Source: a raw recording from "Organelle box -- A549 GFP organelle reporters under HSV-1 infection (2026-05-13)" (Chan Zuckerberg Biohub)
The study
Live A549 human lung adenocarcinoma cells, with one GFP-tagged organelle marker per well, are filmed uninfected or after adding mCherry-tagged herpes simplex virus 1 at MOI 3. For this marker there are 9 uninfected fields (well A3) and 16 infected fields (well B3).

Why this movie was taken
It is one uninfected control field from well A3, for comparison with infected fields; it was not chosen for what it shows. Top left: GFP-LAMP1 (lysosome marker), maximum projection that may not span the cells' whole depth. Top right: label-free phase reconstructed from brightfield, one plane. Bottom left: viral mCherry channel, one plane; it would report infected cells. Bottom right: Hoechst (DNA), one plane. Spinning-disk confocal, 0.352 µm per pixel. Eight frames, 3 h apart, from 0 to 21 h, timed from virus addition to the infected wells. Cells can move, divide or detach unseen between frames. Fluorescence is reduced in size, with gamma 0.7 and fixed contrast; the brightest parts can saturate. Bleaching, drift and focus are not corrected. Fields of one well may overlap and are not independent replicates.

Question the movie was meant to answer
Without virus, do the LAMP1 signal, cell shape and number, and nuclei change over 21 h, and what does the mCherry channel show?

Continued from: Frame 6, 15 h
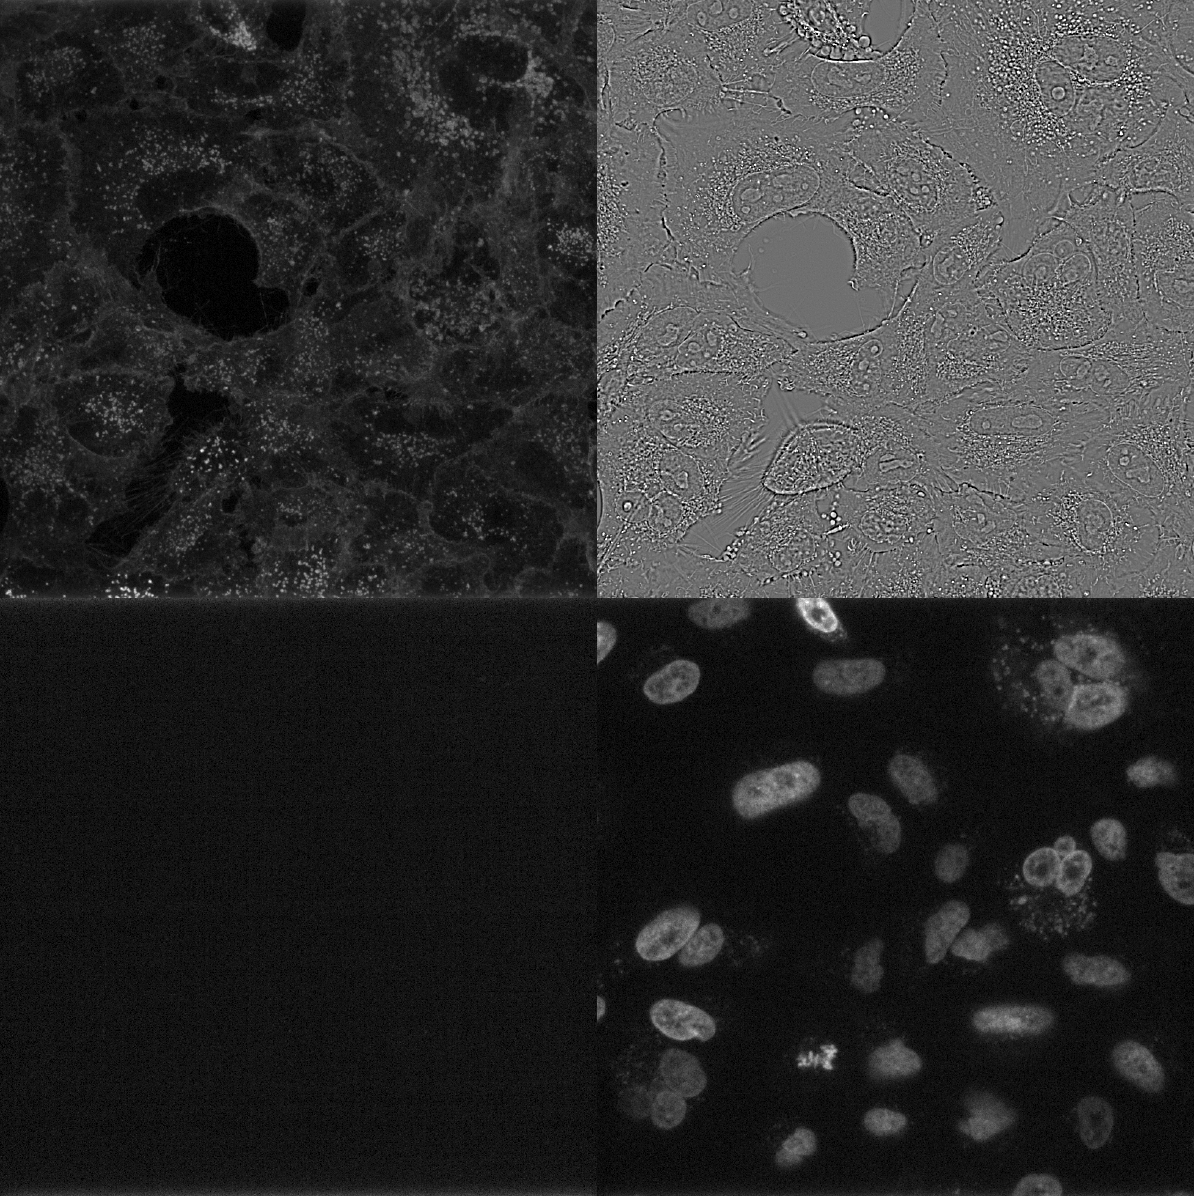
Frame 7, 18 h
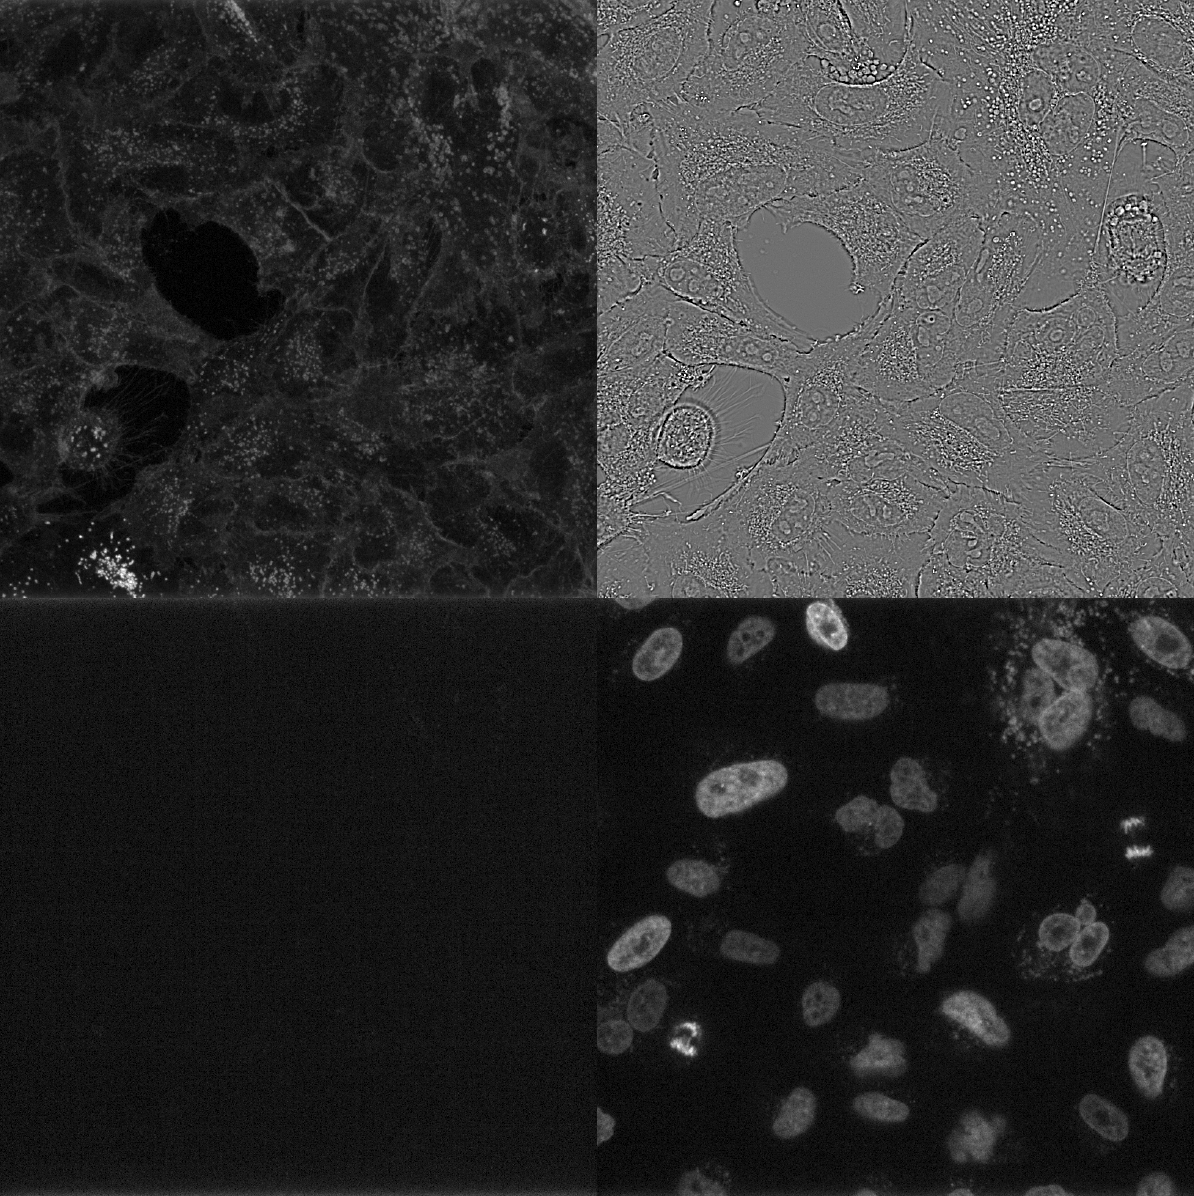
Uninfected cells are still proliferating: two are now in mitosis, at different stages. Near the multinucleate cells, one has separated its chromosomes into two parallel Hoechst sets about 10 µm apart inside an elongated, thick cell. This is anaphase, when cohesin has been cut and the spindle pulls sister chromatids apart. The other has rounded up beside the fibre-crossed gap, which has widened around it, anchored by fanning GFP-LAMP1-positive retraction fibres, with its chromosomes in a ring. That fits prometaphase or a plate seen end-on. It is probably not the 15 h mitotic cell but the neighbour whose notched nucleus lay here; the earlier cell may have divided unseen or moved. Its lysosomes remain separate puncta.

The large hole persists almost unchanged in area. A cell with very bright LAMP1 puncta has moved further in from the field's edge, so this local brightening reflects cell differences and movement. The large three-nucleus cell's Hoechst specks are brighter and more widespread and overlap its LAMP1 compartments, perhaps dye or autofluorescent material accumulating in them, or a focus change. The compact bright nucleus remains smooth and intact, again against death. mCherry shows no infection-like signal, but very faint specks now ring the large multinucleate cell's nuclei, where its Hoechst specks and lysosomes lie; autofluorescence fits best.

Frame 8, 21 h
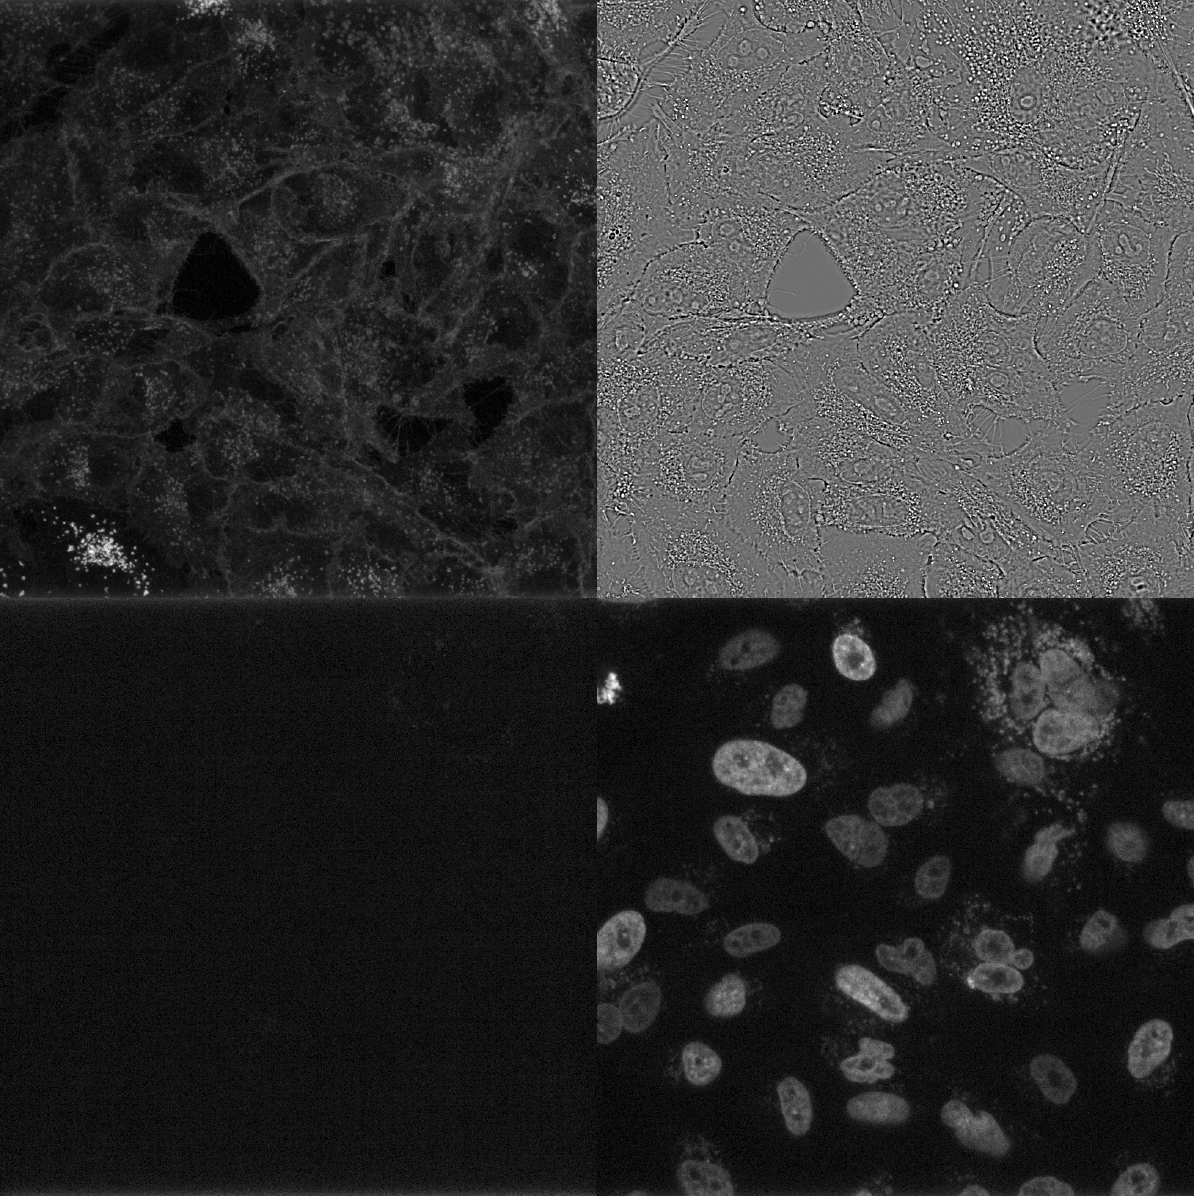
Uninfected cells are completing mitosis and re-spreading. Where the ring-chromosome cell was rounded up, two interphase nuclei of nearly equal size and Hoechst content now lie about 26 µm apart, probably its daughters, and cells have reclaimed most of that gap. Two similar nuclei near the former anaphase site are likely daughters too. At the field's edge another cell has rounded up with condensed chromosomes and retraction fibres, probably the one whose interphase nucleus lay nearby.

The sheet keeps remodelling: cells have narrowed the large hole to a taut-edged triangle, less than half its earlier area, while small fibre-crossed gaps opened elsewhere. LAMP1 remains in separate puncta, the brightest almost all in one edge cell with little surface signal. In most cells the puncta have dimmed far more since 0 h than the diffuse GFP-LAMP1 signal, so uniform bleaching alone may not explain it; thinning or turnover could contribute. The large multinucleate cell's Hoechst specks still surround its nuclei, and it may contain a fourth, overlapping nucleus. The compact bright nucleus persists intact.

mCherry shows no infection-like signal; the very faint specks over the multinucleate cell are slightly clearer and probably autofluorescence. Thus lobed nuclei, gaps and rounding all occur without virus.

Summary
A549 cells crawl, adhere, pull on neighbours and divide, while microtubule-based transport probably keeps their lysosomes arranged around the nucleus. At 0 h the cells formed a sheet around wide gaps. The central gap shrank from about 6200 to 850 µm² by 6 h and was sealed by 9 h, mainly by spreading and moving. The sheet stayed dynamic: a hole of about 1400 µm² opened by 15 h where a big cell had probably withdrawn toward its nucleus, then narrowed to a taut triangle of about 600 µm² by 21 h. In this field mitosis was caught only late, with a condensed chromosome band at 15 h, a chromosome ring and an anaphase at 18 h, and probable daughters plus another mitotic cell at 21 h. An overlapping field of the same well shows mitotic cells just outside this view at 9 h, so the late timing is a sampling effect. GFP-LAMP1 stayed in separate puncta that followed cell shape, with weaker signal at cell borders and on retraction fibres. Lobed and multiple nuclei were present throughout. A cell with a compact, bright nucleus stayed intact and motile from 9 to 21 h, so this movie shows no clear death.

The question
The movie answers the question partly. Without virus, cells flattened, crowded together and sometimes rounded for mitosis, and nuclei in view roughly doubled (about 20 at 0 h, 40 at 21 h). Division contributed at 15–21 h, but entry and focus also added nuclei, so this is not a growth rate. Lobed and multiple nuclei occurred without infection. LAMP1 kept its punctate pattern, but puncta dimmed steadily, by about 60% in contrast, while the diffuse GFP-LAMP1 signal fell by about a fifth. Other uninfected fields, and an infected one more mildly, also dimmed, so puncta loss must not be credited to virus without this baseline. Bleaching, thinning and lower protein level remain unseparated, and a bright cell entering late runs against the trend. mCherry is the clearest answer: no cell filled with signal, unlike cells in an infected field from about 12 h, and only very faint specks lay over one multinucleate cell from 15 h. One field cannot represent the well.

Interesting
1. Hoechst specks outside the nucleus shared the LAMP1 zone in multinucleate cells. In the larger cell, whose LAMP1 compartments look swollen, they became more widespread (12–18 h) and overlapped faint mCherry-channel specks (15–21 h). Lysosomes may trap dye, but protonated Hoechst is weakly fluorescent (PMC7674423), so broad-spectrum autofluorescence, as from poorly digested lysosomal material (PMC10740933), is a strong alternative. Confidence is moderate; image dye-free cells, and colocalise specks with LAMP1 in matched planes, with and without bafilomycin.

2. Multinucleate cells survived and migrated for many hours, one covering about 50 µm in 3 h (9–12 h). Failed cytokinesis, fusion or chromosome missegregation could produce them. Their persistence is fairly certain, their origin unknown; film histone- and membrane-labelled cells every few minutes and test for p53 arrest.

3. The late-entering cell had intense LAMP1 puncta but about half its neighbours' diffuse signal (21 h). Two similar cells in another uninfected field were bright from 0 h, so this is probably a stable cell-to-cell difference. Such cells may send less GFP-LAMP1 to the surface, degrade it slowly, or hold more lysosomes. Confidence is low on the cause, since expression differs; compare surface with total LAMP1 by antibody and measure lysosomal proteolysis in sorted clones.

